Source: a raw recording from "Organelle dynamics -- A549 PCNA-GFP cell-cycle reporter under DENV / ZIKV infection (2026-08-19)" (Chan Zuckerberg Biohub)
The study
Live A549 human lung adenocarcinoma cells, endogenously tagged with PCNA-GFP, were left uninfected (well B2) or infected with Dengue (B3) or Zika virus (B4) at MOI 5, with 70,000 cells seeded per well. Each condition has 25 fields, imaged in 3D on the mantis correlative label-free and light-sheet microscope. The collection pairs a cell-cycle reporter with label-free imaging during infection.

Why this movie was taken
It is one field of the Zika virus well, not chosen for what it shows, so it may be uneventful. Left: PCNA-GFP fluorescence (white), a reporter of S-phase DNA replication foci. Right: label-free phase of the same field, one plane. No channel reports which cells are infected. There are 67 frames, 30 min apart, from 5 to 38 h after infection; 0.227 µm per pixel. Fluorescence is a projection that may not span the cells' whole depth, reduced in size, with gamma 0.55 and fixed contrast; the brightest parts can saturate. Bleaching, drift and focus are uncorrected. Fields of one well can overlap, so they are not independent replicates.
Question the movie can be used to ask: how, if at all, do PCNA-GFP signal, nuclear appearance, cell division and cell shape change over this period in a Zika-exposed culture, and do they differ from uninfected or Dengue fields?

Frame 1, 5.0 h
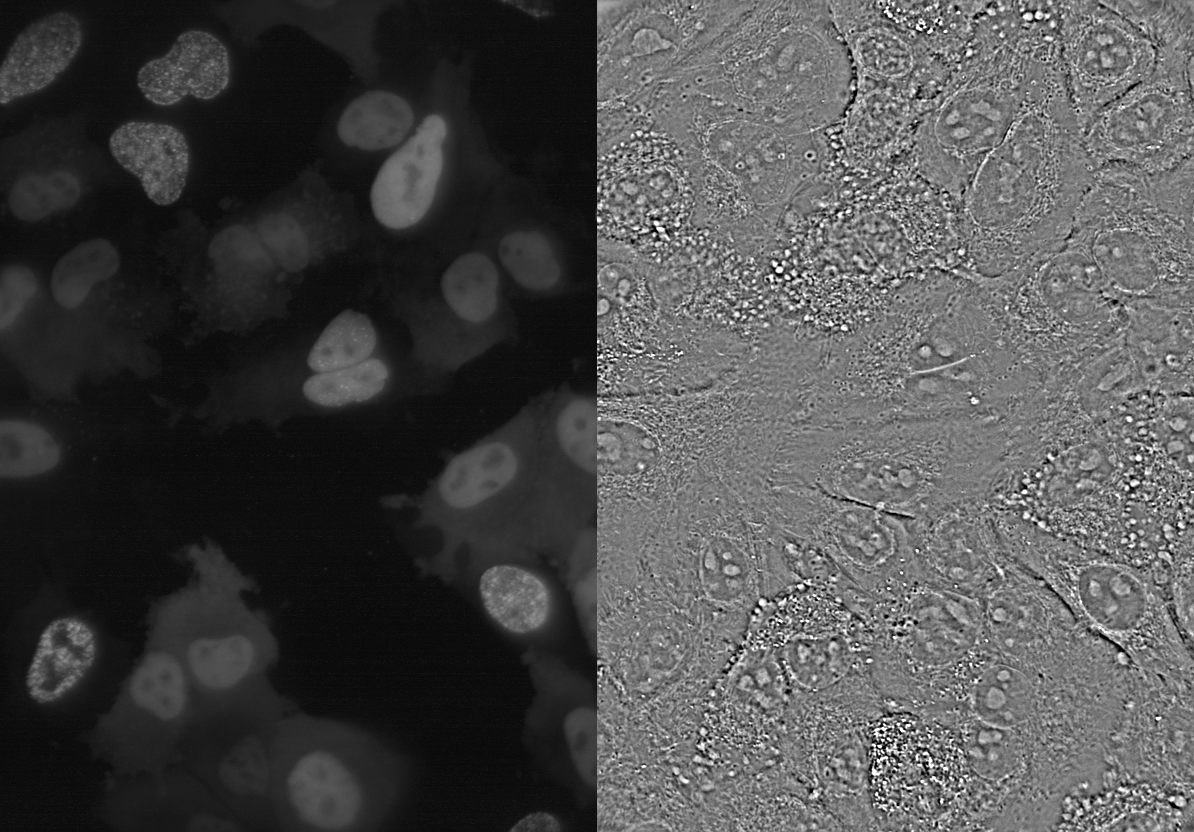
These A549 lung carcinoma cells form a nearly continuous flat sheet and are cycling out of step with one another. PCNA is the sliding clamp that holds DNA polymerases on the template. Its GFP-tagged form stays diffuse in the nucleus in G1 and G2 and gathers into foci where DNA is being copied in S phase. Zika virus replicates its RNA on remodelled ER membranes in the cytoplasm, so this experiment asks whether infection also disturbs the host's replication and division.

At 5 h, several cells are already replicating DNA. Three nuclei near one corner carry many fine foci, as in early to mid S, and so does a bright nucleus on the opposite side. Another has bright foci gathered around its rim and nucleoli, which can mark mid S but also the first hour of replication, so its stage is open. Two abutting nuclei share sparse, small foci, so they are probably in the same phase, either as sisters or in one binucleate cell. Most others are smooth with dark nucleoli, consistent with G1 or G2; the very bright, elongated one may be in G2. Phase shows additional nuclei with no detectable GFP, so the reporter covers only part of the population.

Some cells are packed with refractile granules, probably lipid droplets or lamellar bodies, which A549 cells can make without infection. No cell is visibly rounded for mitosis, and nothing yet identifies an infected cell.

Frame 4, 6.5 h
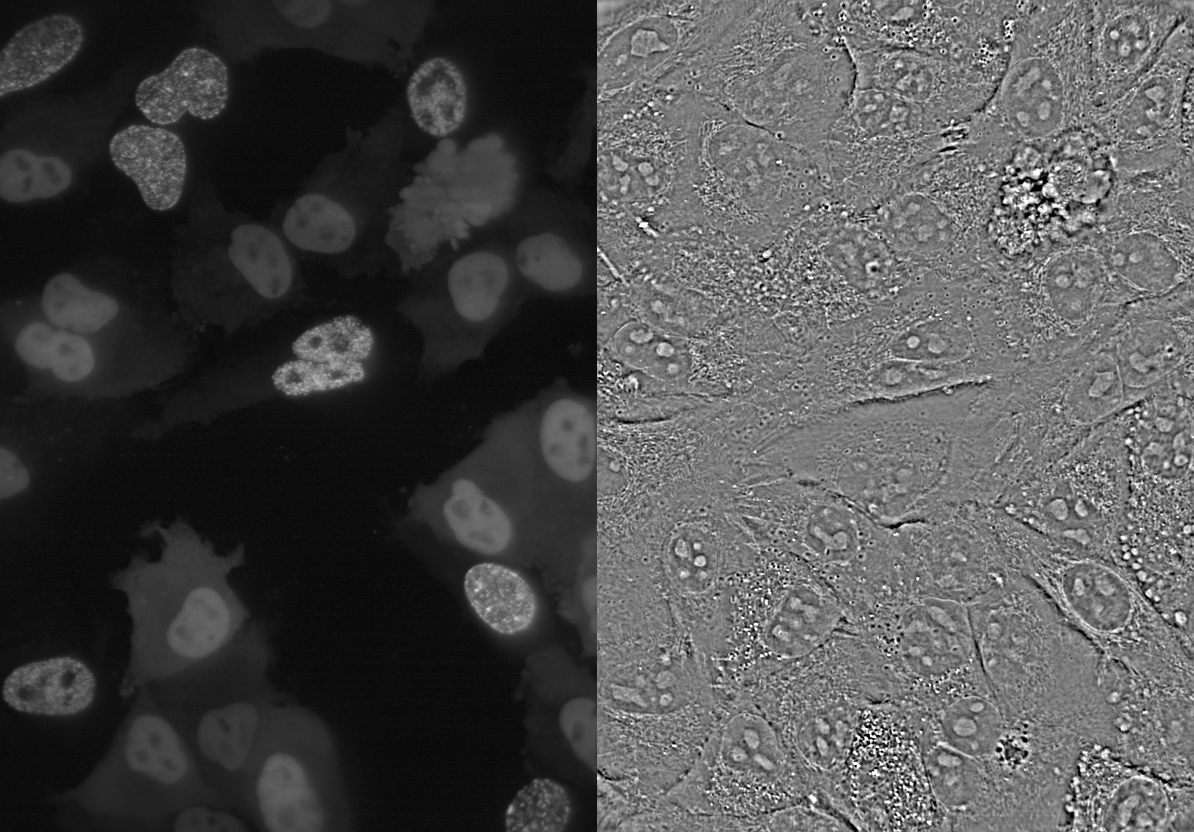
Cells are passing both gates of the cycle: some start DNA replication while another enters mitosis. The paired nuclei enter S phase together: their few foci become many bright ones within half an hour, then a denser pattern by 6.5 h, as PCNA is loaded at newly fired origins. Their synchrony fits sisters or one binucleate cell. The smooth nucleus beside the very bright one also gains foci by 6.0 h, so it had been in G1. The nucleus with rim and perinucleolar foci now has finer, more even ones, so it had probably only just entered S.

The bright elongated nucleus was probably in G2, as guessed. Its cell is round by 6.0 h, with PCNA spread throughout and a faint darker band, consistent with nuclear envelope breakdown and a metaphase plate. By 6.5 h it is heavily blebbed. That could be vigorous cortical blebbing during mitotic exit or early death; no daughter nuclei are visible yet.

None of this requires infection.

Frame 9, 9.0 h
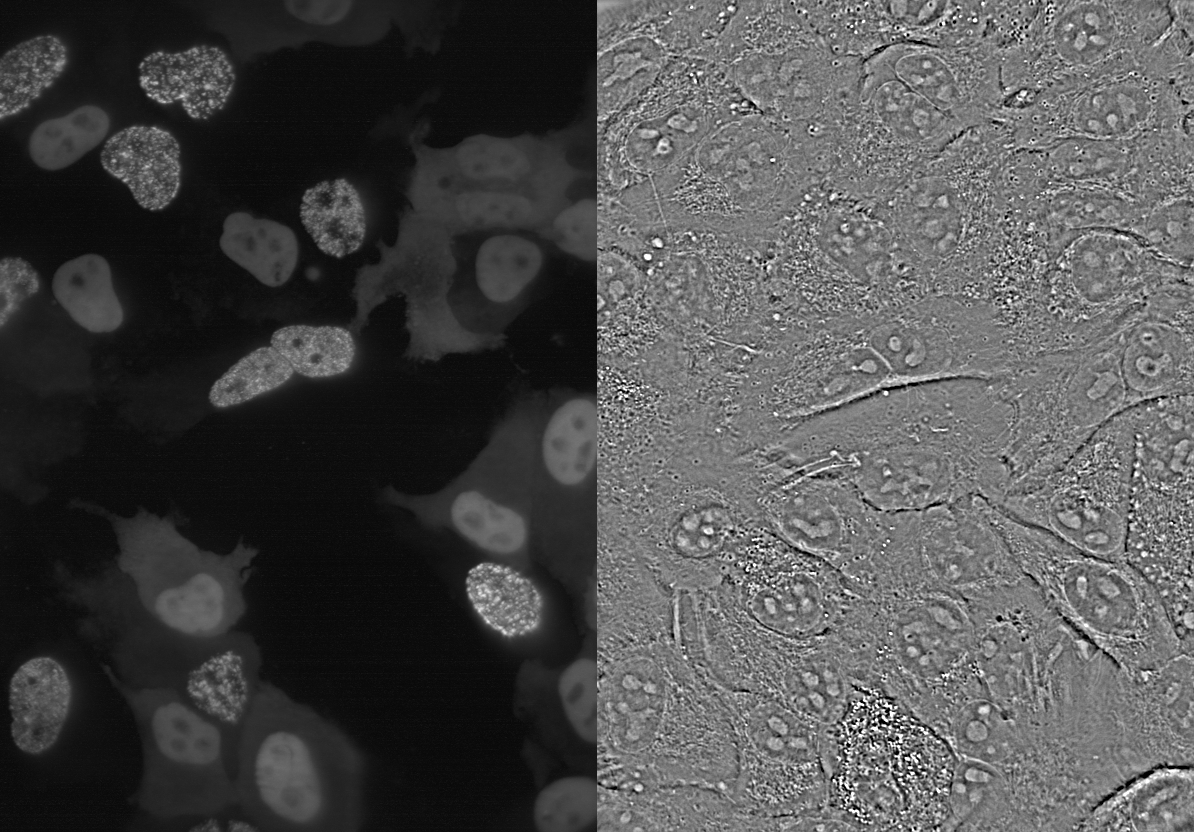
The blebbing cell was leaving mitosis, not dying, but it may not have divided cleanly. By 7.0 h it has flattened and respread, and by 8.0 to 9.0 h two faint, smooth nuclei lie close together in one part of its broad PCNA signal. A line marks that part off from a granular, equally PCNA-filled part in which I see no nucleus. Chromosomes therefore separated into two nuclei, but the cytoplasm seems to have been cut away from both of them, as after a misplaced furrow. Much PCNA remains cytoplasmic, probably because the reforming nuclei have yet to reimport it.

Three more nuclei enter S phase. Two go from smooth or barely speckled to clearly focal by 7.5 h, and a third, among the lower cells, by 8.5 h. In two cases the adjacent nucleus stays smooth, so closeness alone does not synchronise the cycle. The end-to-end pair still advances together, its foci becoming finer and denser. The nuclei near the corner develop coarser, more separate foci, as expected later in S, while one near the lower edge loses its large foci between 7.0 and 7.5 h, probably entering G2.

Replication and division continue in this Zika-exposed field, though individual cells' infection remains unknown.

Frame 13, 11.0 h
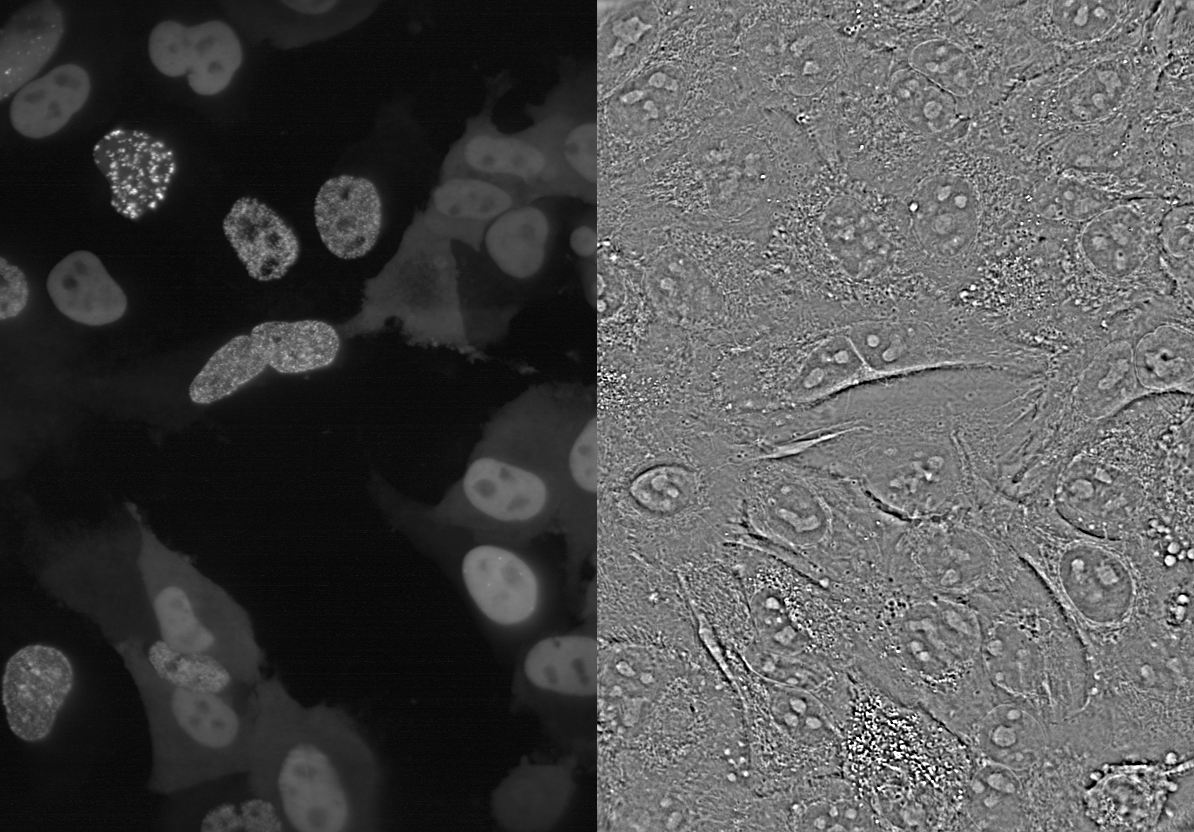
Several cells finish copying their DNA while another begins. Most striking is the bright nucleus at the right: its fine PCNA foci coarsen and become sparser by 10.0 h, then nearly vanish by 10.5 h, leaving a few small ones. That sequence fits late-replicating heterochromatin being finished and PCNA then unloaded as the cell enters G2. The lobed nucleus near the top does the same by 10.0–10.5 h, and its corner neighbour by 11.0 h. The third nucleus of that group now has coarse late-S foci. In contrast, a smooth central nucleus becomes focal by 10.0 h, so it enters S from G1. The abutting pair remains in S phase together.

At the lower edge, the cell that lost its S-phase foci by 7.5 h rounds up by 9.5 h as PCNA disperses through it, so its G2 lasted about 2 h. Two rounded outlines at 10.0 h suggest division, though the field edge cuts them off.

The earlier post-mitotic nuclei now stand out from their cytoplasm, supporting PCNA reimport. Cycling clearly continues in this Zika-exposed field.

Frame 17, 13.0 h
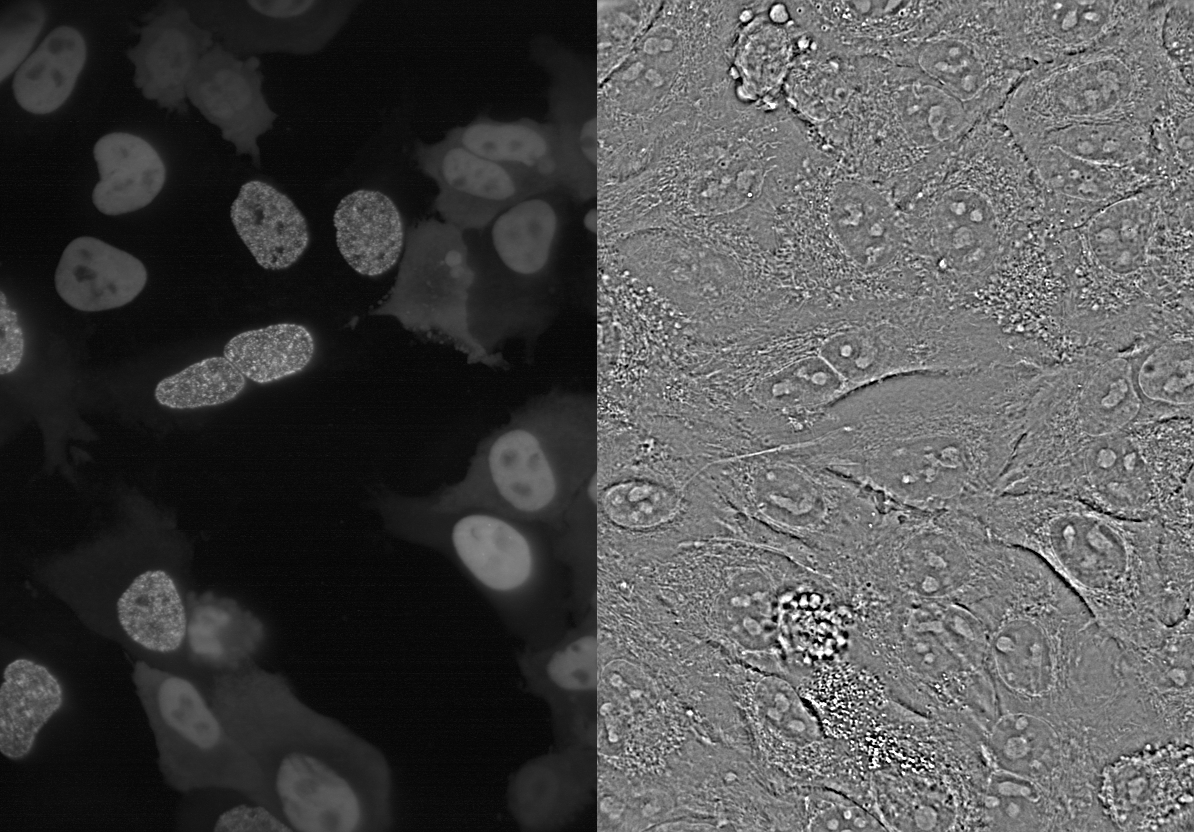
One cell divides while another probably dies, so this Zika-exposed field is still cycling but has now lost a cell. The lobed nucleus near the top, smooth since about 10.5 h, disperses its PCNA as its cell rounds up by 12.0 h. Two rounded daughters are present at 12.5 h, and by 13.0 h they are blebbing and respreading, with PCNA still largely cytoplasmic. If the tracking is right, G2 lasted only about 1.5 h.

The product of the first mitosis is separating: the part holding both nuclei draws away from the granular part without one, where small bright PCNA bodies appear. They could be micronuclei around stray chromosomes or simple aggregates.

The corner nucleus with coarse late-S foci turns smooth by 11.5 h, as expected if PCNA is unloaded on completing replication. The abutting pair keeps replicating in step. Its nuclear rims brighten, suggesting peripheral chromatin is now being copied in mid S. A phase line between them favours two sister cells, without proving it.

In the lower group, a cell with an unspeckled, misshapen nucleus collapses by 13.0 h into a compact, heavily blebbed body that still holds a PCNA-bright core. Apoptosis is likelier than mitosis, but infection cannot be assigned as the cause.

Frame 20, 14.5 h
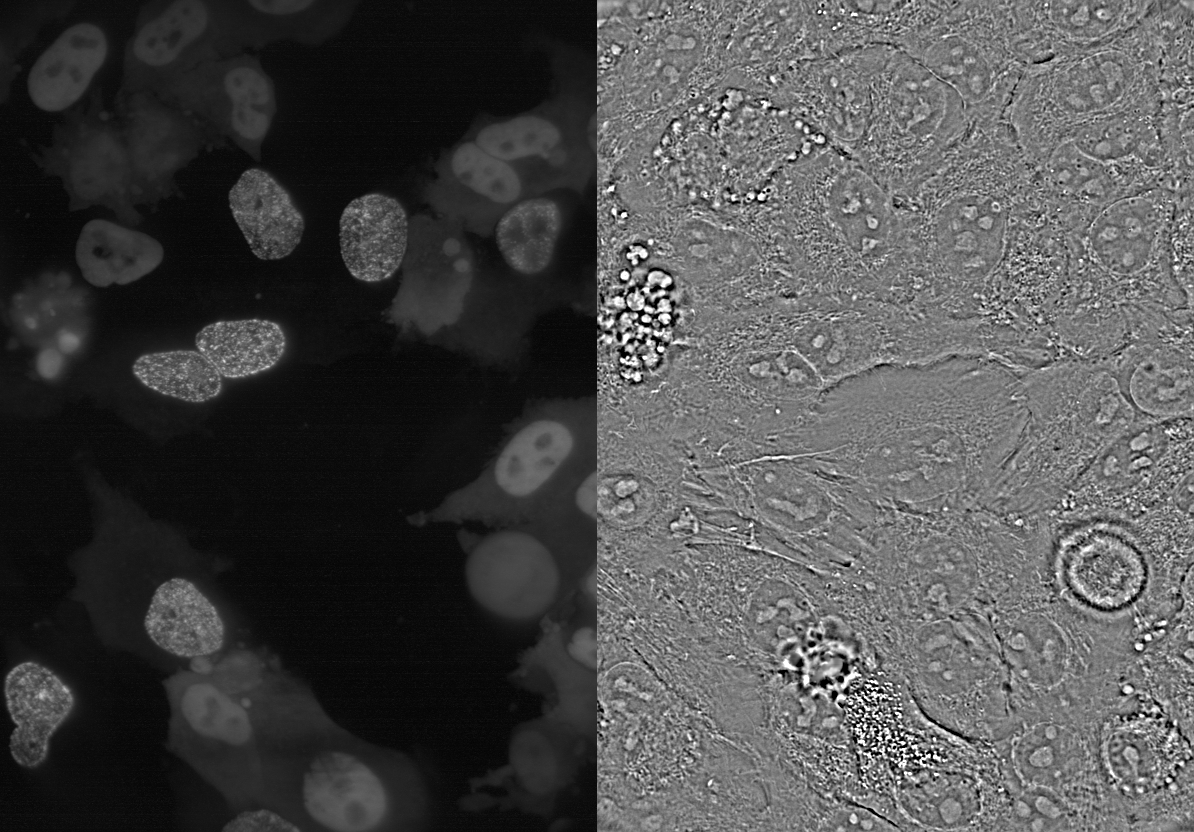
Two cells that had finished replication now enter mitosis, while another cell near the edge appears to die. The notched nucleus near the upper corner disperses its PCNA by 13.5 h as its cell retracts, so its envelope has broken down. Two rounded daughters are present at 14.0 h and are already respreading and blebbing by 14.5 h. The bright nucleus at the right, nearly focus-free since 10.5 h, follows: its cell contracts at 14.0 h and is round with dispersed PCNA by 14.5 h. That puts its G2 near 3.5–4 h, longer than the roughly 1.5 h estimated for the earlier divider.

The previous daughters now have distinct, smooth nuclei with nucleoli, as PCNA returns to G1 nuclei.

At the opposite edge, a granular cell, probably the one with the focal S-phase nucleus, balls up by 14.0 h. Its PCNA-bright core then breaks into several bodies, favouring apoptosis. Infection could contribute, but nothing here shows it.

The abutting pair stays in S phase; a smooth nucleus at the upper right becomes mottled at 14.5 h, possibly starting S.

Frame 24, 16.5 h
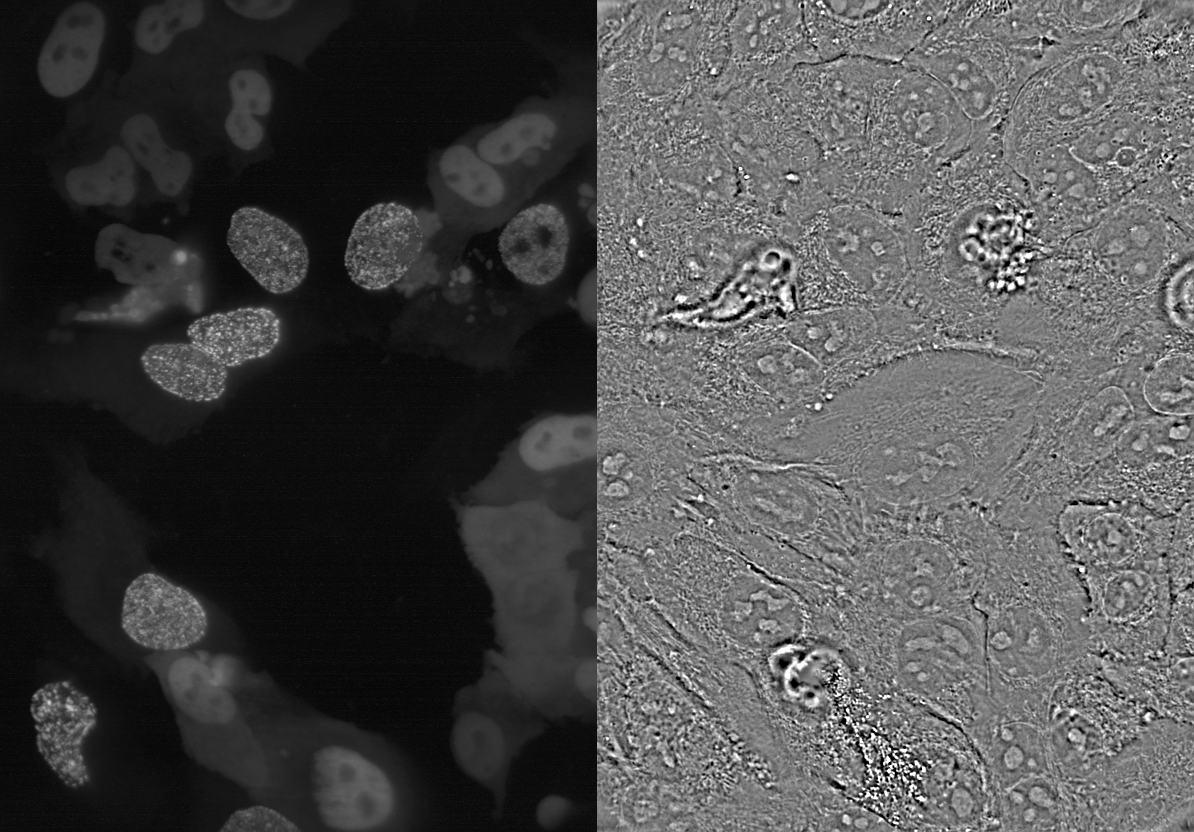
The bright G2 cell at the right completes mitosis, while a leftover of an earlier, faulty division probably dies. The rounded mother has become two daughters by 15.0 h. They flatten by 15.5 h, and phase shows a nucleus with nucleoli in each at 16.5 h, although much PCNA remains cytoplasmic, awaiting reimport. The previous blebbing daughters are further along: two smooth, PCNA-containing nuclei are visible by 15.5 h.

The granular part left by the first mitosis, its PCNA diffuse with a few bright bodies and no evident nucleus, contracts and by 16.0 h is a refractile cluster with scattered PCNA fragments, favouring apoptosis. The part that kept both nuclei stays flat beside it. A fragment without a proper nucleus could die for that reason alone.

The mottled upper-right nucleus is clearly focal by 15.0 h, confirming S-phase entry. The abutting pair's foci become more separate and more prominent at the rim, consistent with progress through mid S. The misshapen lower-left nucleus develops coarser foci, probably nearing late S. The earlier dying cell shrinks into a dense remnant near a smooth nucleus. Infection remains a possible cause of these deaths, not a demonstrated one.

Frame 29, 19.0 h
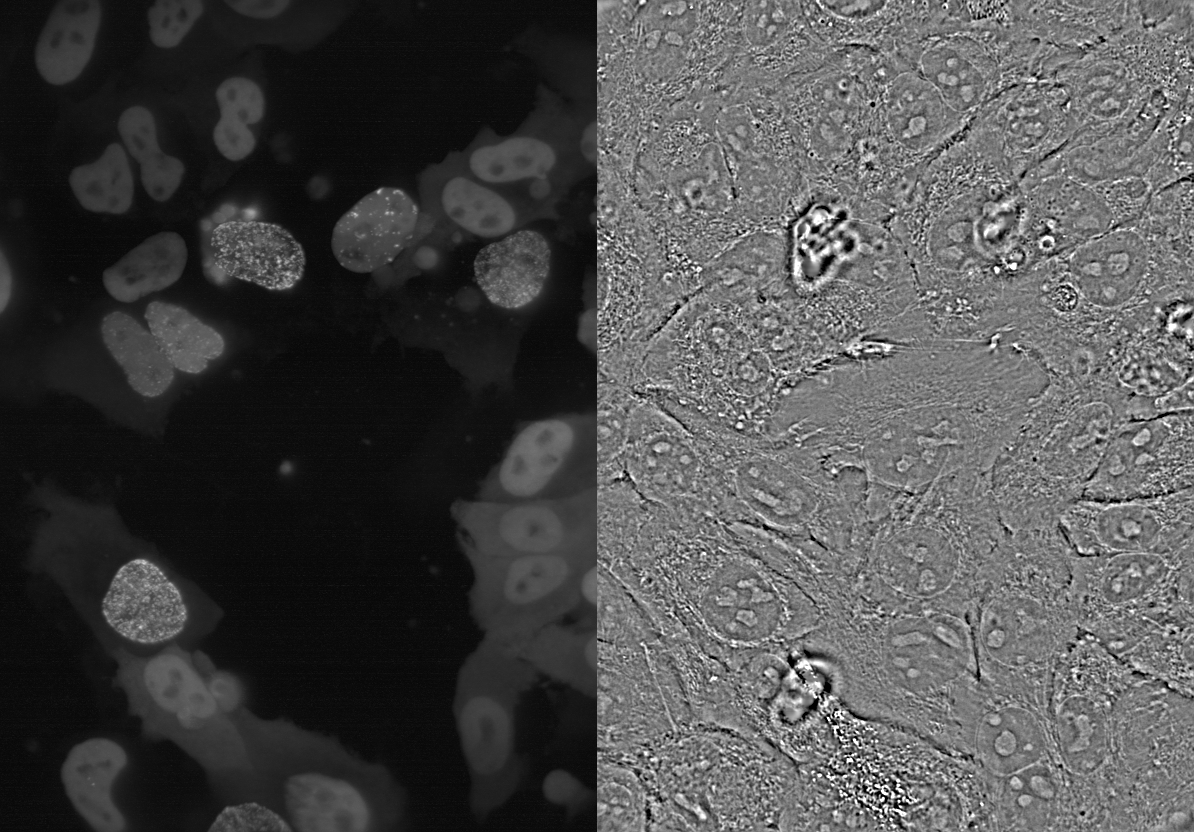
Several cells finish or stop genome replication while unlabelled cells divide. The abutting pair loses most of its PCNA foci together between 16.5 and 17.5 h, about 12 h after entering S. It never showed the few large clusters of late S, so it may have finished or stopped early. The neighbour beside the dead remnant shows a clearer late-S sequence: its foci merge into large clusters by 18.5 h, probably heterochromatin being copied, then mostly disperse by 19.0 h as PCNA is unloaded, again about 12 h after entry. The misshapen lower-left nucleus, as suspected, was in late S; it turns smooth by 18.5 h and probably enters G2, after at least 13 h.

The right-hand daughters now concentrate PCNA in smooth G1 nuclei. At the upper right, a cell without detectable GFP loses its nucleoli at 17.0 h, retracts around a plate-like density at 17.5 h and then respreads, so it was probably in mitosis. At the opposite edge another unlabelled cell retracts, rounds by 18.0 h and respreads by 18.5 h, probably dividing too. The apoptotic remnants become compact or fragment while nuclei beside them continue replicating, so these deaths do not visibly stop their neighbours' cycles.

